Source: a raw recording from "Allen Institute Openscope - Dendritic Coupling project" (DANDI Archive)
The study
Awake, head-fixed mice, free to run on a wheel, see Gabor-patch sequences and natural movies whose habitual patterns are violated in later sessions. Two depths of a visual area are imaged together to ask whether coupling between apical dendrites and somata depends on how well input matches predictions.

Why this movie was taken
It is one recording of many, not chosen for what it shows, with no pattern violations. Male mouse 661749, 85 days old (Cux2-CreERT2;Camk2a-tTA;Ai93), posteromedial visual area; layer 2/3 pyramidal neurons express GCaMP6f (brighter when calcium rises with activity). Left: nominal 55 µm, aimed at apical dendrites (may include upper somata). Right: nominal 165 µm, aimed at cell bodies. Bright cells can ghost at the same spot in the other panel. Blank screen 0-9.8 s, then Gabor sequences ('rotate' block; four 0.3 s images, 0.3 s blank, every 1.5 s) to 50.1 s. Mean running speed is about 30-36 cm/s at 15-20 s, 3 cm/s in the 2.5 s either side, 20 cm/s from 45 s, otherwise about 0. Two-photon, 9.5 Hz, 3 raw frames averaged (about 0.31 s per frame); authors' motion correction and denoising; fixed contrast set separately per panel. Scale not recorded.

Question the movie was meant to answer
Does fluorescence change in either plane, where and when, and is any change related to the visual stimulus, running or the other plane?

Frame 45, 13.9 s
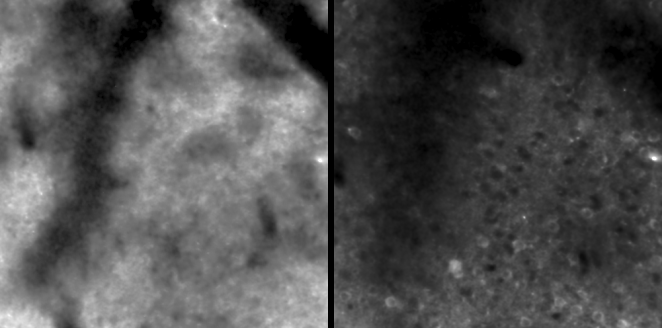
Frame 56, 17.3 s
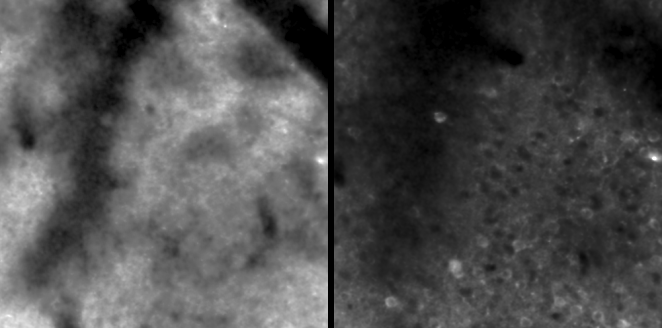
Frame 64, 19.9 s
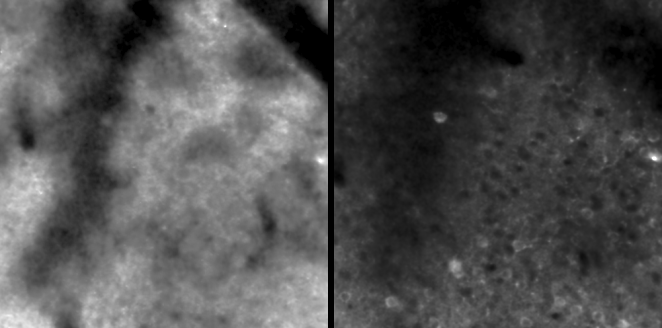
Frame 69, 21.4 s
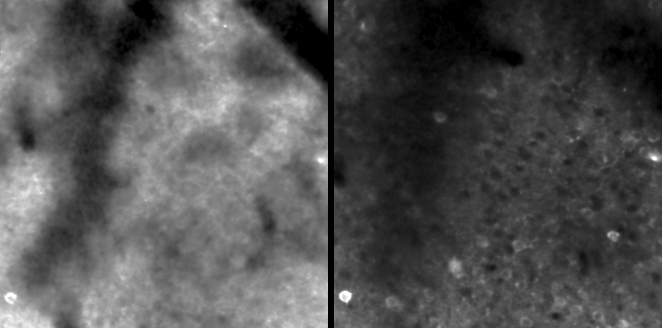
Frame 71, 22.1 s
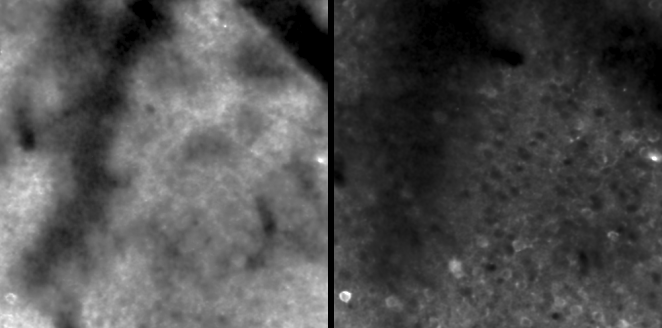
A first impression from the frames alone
Two shaded layer 2/3 somata fire in the same order, with similar lags, after both running onsets. Seen: one soma peaks at about 14.2 s and again at 46.6 s. The recurring soma becomes visible at 15.8 s (steepest at 16.7-17.0 s) and again at 49.2-49.5 s. Relative to the recorded movement onsets (about 12.5 s and 45 s), the first lags by about 1.5 s and the second by about 3.5-4.5 s in both runs. The positions match between runs. Inference: the cells may be recruited in a fixed order by time since locomotion onset, distance run or an arousal transient, and not by running as such. The existing notes treat running as inconsistently linked because they compare event counts, not order. Limits: two runs only, onsets read from coarse speed values, denoising blurs onsets by up to about 3 s, and the recurring soma also fires at rest (1.3, 36.2 s).

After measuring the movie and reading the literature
Two brain cells fire in order, probably coincidence
Two nerve cells in a mouse's visual brain lit up in the same order, about three seconds apart, in both running bouts, but similar repeats occur between other cells without running, so two bouts cannot show that running sets the order.

The deciding test, aligning raw traces to every running onset with the wheel signal, could not be run here: the clip holds two bouts and speed only as 2.5 s averages. What follows is limited to one pair of cells.

The order is real. In the deeper plane soma A lights at 14.2 and 46.7 s, and soma B rises most steeply at about 16.7-17.0 and 49.2-49.5 s; frames show the same ring-shaped bodies. The spacing is 2.8 s, then 2.8-3.2 s, in 2 of 2 bouts. Motion, saturation, repeated frames and crosstalk do not explain it.

Processing did shape the timing. Transients carry a shoulder about 3 s either side of the peak, as expected (inference) from a denoiser borrowing neighbouring frames, so B's first visibility at 15.8 s is mostly shoulder. Averaging limits timing to about 0.3 s, which cannot create the order. Excerpting 480 of 37,456 raw frames is why n is two, and it cuts run 2 after 5.1 s.

The lag from onset is unresolved. Over 20 plausible onset combinations, both cells match in 12, B alone in 2, neither in 6. In the 12, shift tests give p=0.005-0.044, uncorrected for picking the pair, events and windows. Only 1 of 2 A events and 2 of 5 B events fall in fast-running bins, and correlations with speed are not significant.

Some measurements go against a coincidence reading. Within the comparable first 5.1 s, the only two cells active in run 1 both recurred in run 2 with matching lag, although they are 2 of 8 cells with events in run 2. Shifting A against B reproduces the spacing in 2.5% of shifts, and repeated-lag pairs exceed independent chance (6 vs 2.5, P=0.03).

Yet that excess is not tied to running. Of 4 distinct repeating pairs, A-B alone follows both onsets, and two repeat at rest with equal precision. B also fires at 36 s without A. A stationary mouse shows many repeats too (76 vs 62). Slow shared states plus many pairs can produce this; the cause is untested.

Nearest in print, PMC11281783 captions a latency distribution for L2/3 neurons after locomotion onset; PMC8967903 reports diverse speed tuning including PM. I found no cell-by-cell order after spontaneous running, but my searches were few and matched titles and abstracts. Neither of two running replicates supports it: V1 gave 0 of 80 ROIs at nominal onsets, and layer 5 had no power.

Verdict: order confirmed in 2 of 2 bouts, onset lags unresolved, fixed recruitment undecidable and less likely than coincidence or shared state.

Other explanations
1. Fixed, different latencies after running or arousal onset (the reader's idea), about 20%. For: consistent spacing and the uncorrected p values above. Against: n=2, onsets unknown to about 2 s, 8 of 20 onset combinations fail, B fires at rest, order also repeats at rest between other cells. Deciding test (raw traces at every onset) cannot be run here.
2. Gabor-driven firing, about 8%. A and B events during Gabors fall at 0.69-1.38 s of the 1.5 s cycle, but phase clustering is not significant (6 events, p=0.27; all cells 24 events, p=0.50). B also fires during the blank.
3. Denoising or motion creates the events, about 3%. Against: ring-shaped somata, small shift, sharp edges.
4. Crosstalk from the other plane, about 1%. Left-panel changes are small relative to right: slope 0.009 for A and 0.025 for B, against 0.09-0.15 for three brighter cells.
Remainder about 4%: something else.

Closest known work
- Nearest: PMC11281783 (opened at matching passages). Same: L2/3 visual cortex neurons aligned to locomotion onset; Figure 1 supplement 1B is captioned as the distribution of time to first significant response (figure not viewed). Differs: no fixed order between identified cells in the passages read. Left as new: only a candidate order in one pair of PM cells, over two bouts.
- PMC8967903 (opened at passages). Same: includes VISpm layer 2/3; diverse tuning to running speed. Differs: not latency or order.
- PMC11810104 (opened at passages). Same: most L2/3 neurons increase activity at running onset. Differs: auditory cortex, no order claim seen.
- PMC10860604 (opened at passages). Same programme and Gabor paradigm; running only as a control.
- PMC10712950 (not opened; abstract opening). Time and distance cells in rats on a treadmill. Differs: hippocampus.

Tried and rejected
- Timing running onset from brain motion: residual shifts are slow and <=0.16 px after correction, so no usable onset.
- A distance-run account: not testable with 2.5 s speed bins.
- A third matched automatic ROI, (217,190) at 13.6 and 45.1 s: weak, and drops out at 13.5/45.5 s.
- My earlier statement that the match simply disappears with a later run 1 onset was too strong: at 14 s it holds for 3 of 4 run 2 onsets; at 14.5 s for none.
- My earlier use of 'most cells did not repeat' was too strong: run 2 is cut at 5.1 s, so late run 1 cells (F, J at about 21 s) could not repeat.
- rec_15984754 and rec_15984278 as tests: the first detection missed cells visible in rec_15984278; rerun lower, it still has no power.

